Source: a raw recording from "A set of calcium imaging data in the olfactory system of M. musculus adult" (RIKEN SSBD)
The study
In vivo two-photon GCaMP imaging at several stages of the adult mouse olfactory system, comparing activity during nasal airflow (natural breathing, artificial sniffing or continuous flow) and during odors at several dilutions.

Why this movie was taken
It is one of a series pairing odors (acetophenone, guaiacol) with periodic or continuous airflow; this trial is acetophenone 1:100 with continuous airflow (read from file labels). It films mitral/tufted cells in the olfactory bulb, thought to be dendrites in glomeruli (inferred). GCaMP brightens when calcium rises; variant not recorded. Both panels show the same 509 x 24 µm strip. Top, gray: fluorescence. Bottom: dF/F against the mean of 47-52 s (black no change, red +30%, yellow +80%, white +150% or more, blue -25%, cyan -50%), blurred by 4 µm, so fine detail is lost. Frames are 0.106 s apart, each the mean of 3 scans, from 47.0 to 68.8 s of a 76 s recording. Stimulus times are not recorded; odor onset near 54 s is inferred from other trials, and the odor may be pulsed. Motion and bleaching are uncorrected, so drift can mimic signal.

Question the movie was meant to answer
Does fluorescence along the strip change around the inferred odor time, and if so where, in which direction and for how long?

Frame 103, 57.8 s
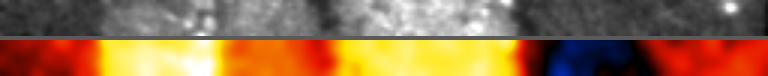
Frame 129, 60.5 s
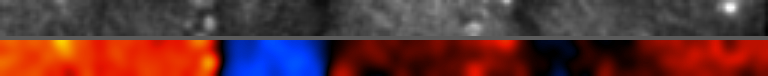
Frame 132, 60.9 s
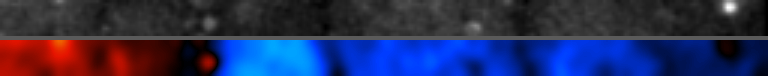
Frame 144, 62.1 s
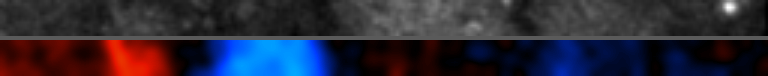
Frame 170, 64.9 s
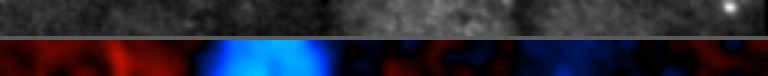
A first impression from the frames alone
Suppression of the first patch reaches its floor only after the excitation stops, so volleys may ride on a falling baseline. Seen: the trough between late volleys is about -24%, but when no further volley comes the patch drops to about -39% (60.9 s) and later about -43%. From the fifth to the last volley the peak falls by about 34 points (about 60% to 26%), while the trough falls by about 13 points (-11% to -24%). Inference: two processes may overlap, a slow downward shift of the baseline and a loss of response size. Ending the drive would then expose suppression that the volleys had partly hidden. This differs from simple adaptation, which would shrink peaks without pushing troughs below baseline, and from an off-response that starts at odor end.

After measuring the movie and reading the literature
Odor bursts shrink, then a long silence
In one patch of the mouse smell-processing centre, responses to repeated acetophenone pulses shrank and the signal between them fell below its starting level, and after the last pulse the patch stayed dark for at least six seconds in both steady-airflow trials, but whether the underlying level sank slowly or dropped at once cannot be told.

The observation is real. Patch 1, probably one glomerulus of mitral/tufted dendrites (inferred), is tonically bright, gives ten volleys about 0.6 s apart, then goes dark. Peaks fall from +0.97 to +0.26, troughs from +0.20 to about -0.22, and after the last volley the signal settles at -0.39, later -0.43. Movie 65 repeats this closely. Shrinking volleys, falling troughs and a deep floor appear in 4 of 4 acetophenone trials and 0 of 2 guaiacol trials, which show only small pulse-locked dips. Neighbouring patches recover within about a second and there is no lasting shift, so drift or bleaching is not the cause. The floor is about as dark as a gap between patches, so tonic signal is probably almost gone (inference).

The interpretation is partly right. A downward shift of baseline is needed: shrinking pulses alone fail (RSS 3.55 against 0.11-0.18), and a suppression beginning at odor end fits worse. But that the shift is slow is not established. With one fixed pulse shape, 4 of 4 trials prefer a fall over 1.2-3 s. Once pulse shape may change with size, that preference disappears in both continuous trials and turns towards an immediate drop in both periodic ones. Simulations of the two cases overlap, and amplitude-dependent indicator decay can mimic a slow fall. Deconvolution gives either answer depending on the unknown decay time. Stopping the odor after different pulse numbers would decide; these files cannot.

"Reaches its floor only after the excitation stops" is also misleading. The final drop is the decay seen after earlier volleys, uninterrupted by another pulse. The end of odor most likely exposes the floor rather than producing it.

The mid patch also falls steeply between volleys after deconvolution, yet resumes about half a second after the last one. Patch 1 does not: at least 6 s of silence in 2 of 2 continuous trials, against about 1.2-1.5 s in 2 of 2 periodic trials. Bleed-through may inflate late volleys, especially in the periodic trials. Cause is untested.

Mitral/tufted glomeruli excited by odor and then suppressed afterwards are described in PMC13066794; adaptation and switches to suppression in PMC8474650; adapting and suppressive inhalation responses in PMC8059884. The probable source, Iwata et al. 2017, was not readable and may plot these traces. This is a repeatable case of a known kind, from one patch in one field; only the airflow dependence of recovery was not found in the passages read.

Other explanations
1. Slow baseline fall plus shrinking bursts (the reader's): about 45%; evidence above.
2. Immediate floor plus shrinking bursts, with indicator decay lifting early troughs: about 40%. For: flexible per-trial fits equal or better; deconvolution with tau 0.3 s is at the floor by about volley 2. Against: with tau 0.2 s inferred activity falls gradually, -0.02 to -0.41; rigid-shape fits are worse in 4 of 4 trials; a trough-against-peak line misses the floor (-0.89 and -0.82 predicted, about -0.41 seen).
3. Pulse-size loss on an unchanged baseline: <2%.
4. Off-response starting at odor end as sole cause: about 5%. A small shared dip at 60.9 s exists.
5. Drift, focus, bleaching, splice: <3%. Neighbours return to baseline and patch 1 recovers in periodic trials.
6. Bleed-through from neighbours: partial in 65 and 66; possibly most of the late volleys in 67 and 68 (0.07-0.10 vs 0.057 in the gap). It cannot make the floor.
Processing: 3-scan averaging and 0.106 s sampling clip and jitter single peaks; the 4 um blur mixes edges; unsubtracted offset shrinks dF/F. None can make a 6 s floor, which is also in the grey panel. The excerpt ends at 68.8 s, so full recovery is not seen.

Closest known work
Nearest: PMC13066794 (opened): two-photon GCaMP6f imaging of mouse mitral/tufted glomeruli, acetophenone among the odors; ON-responding glomeruli are suppressed after odor offset, inverted OFF states outlast the odor. Same: excitation then suppression outlasting odor. Differs: 5 s odor presentations; no separation of burst size from baseline and no continuous-versus-periodic airflow contrast in the passages read.
PMC8474650 (opened): mitral/tufted output adapts more than input; 18 of 500 glomerular measurements switch to suppression on later presentations. Differs: 6 s between pulses.
PMC8059884 (opened): adapting and suppressive glutamate and calcium signals over successive inhalations; suppression usually with reduced glutamate. Differs: no post-odor floor analysis in passages read.
PMC8275716 (opened): odor reduces mitral/tufted calcium and spikes. PMC8127944 (opened): nothing relevant in passages returned. PMC4585128 (abstract opening only): habituation after 30 s of odor.
Left as new: only the airflow dependence of recovery, 2 trials against 2.

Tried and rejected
- Slow-versus-immediate baseline by template fit: rigid shape favours slow in 4 of 4 trials; amplitude-dependent shape removes this in 2 of 2 continuous trials and reverses it in 2 of 2 periodic ones; simulations do not separate them. My earlier reading of the joint AIC as moderate support for a slow fall is withdrawn.
- Grey panel and patch-core versions of the joint fit still lean to 2 s (0.079 vs 0.097; 0.067 vs 0.090), but share the pooled-shape mismatch.
- Exponential pulses, step floor versus ramp: AIC difference 2-7.
- Trough-against-peak line as a floor predictor: overshot; the remaining fraction falls 0.45 to 0.28.
- Deconvolution: depends on the unknown decay time.
- Volley 1 included: RSS 0.41-0.63; its shape is broader.
- The 62-66 s floor window for movies 67 and 68 in a check was invalid (sniff responses had resumed); discarded.
- Last literature search was refused, quota used.

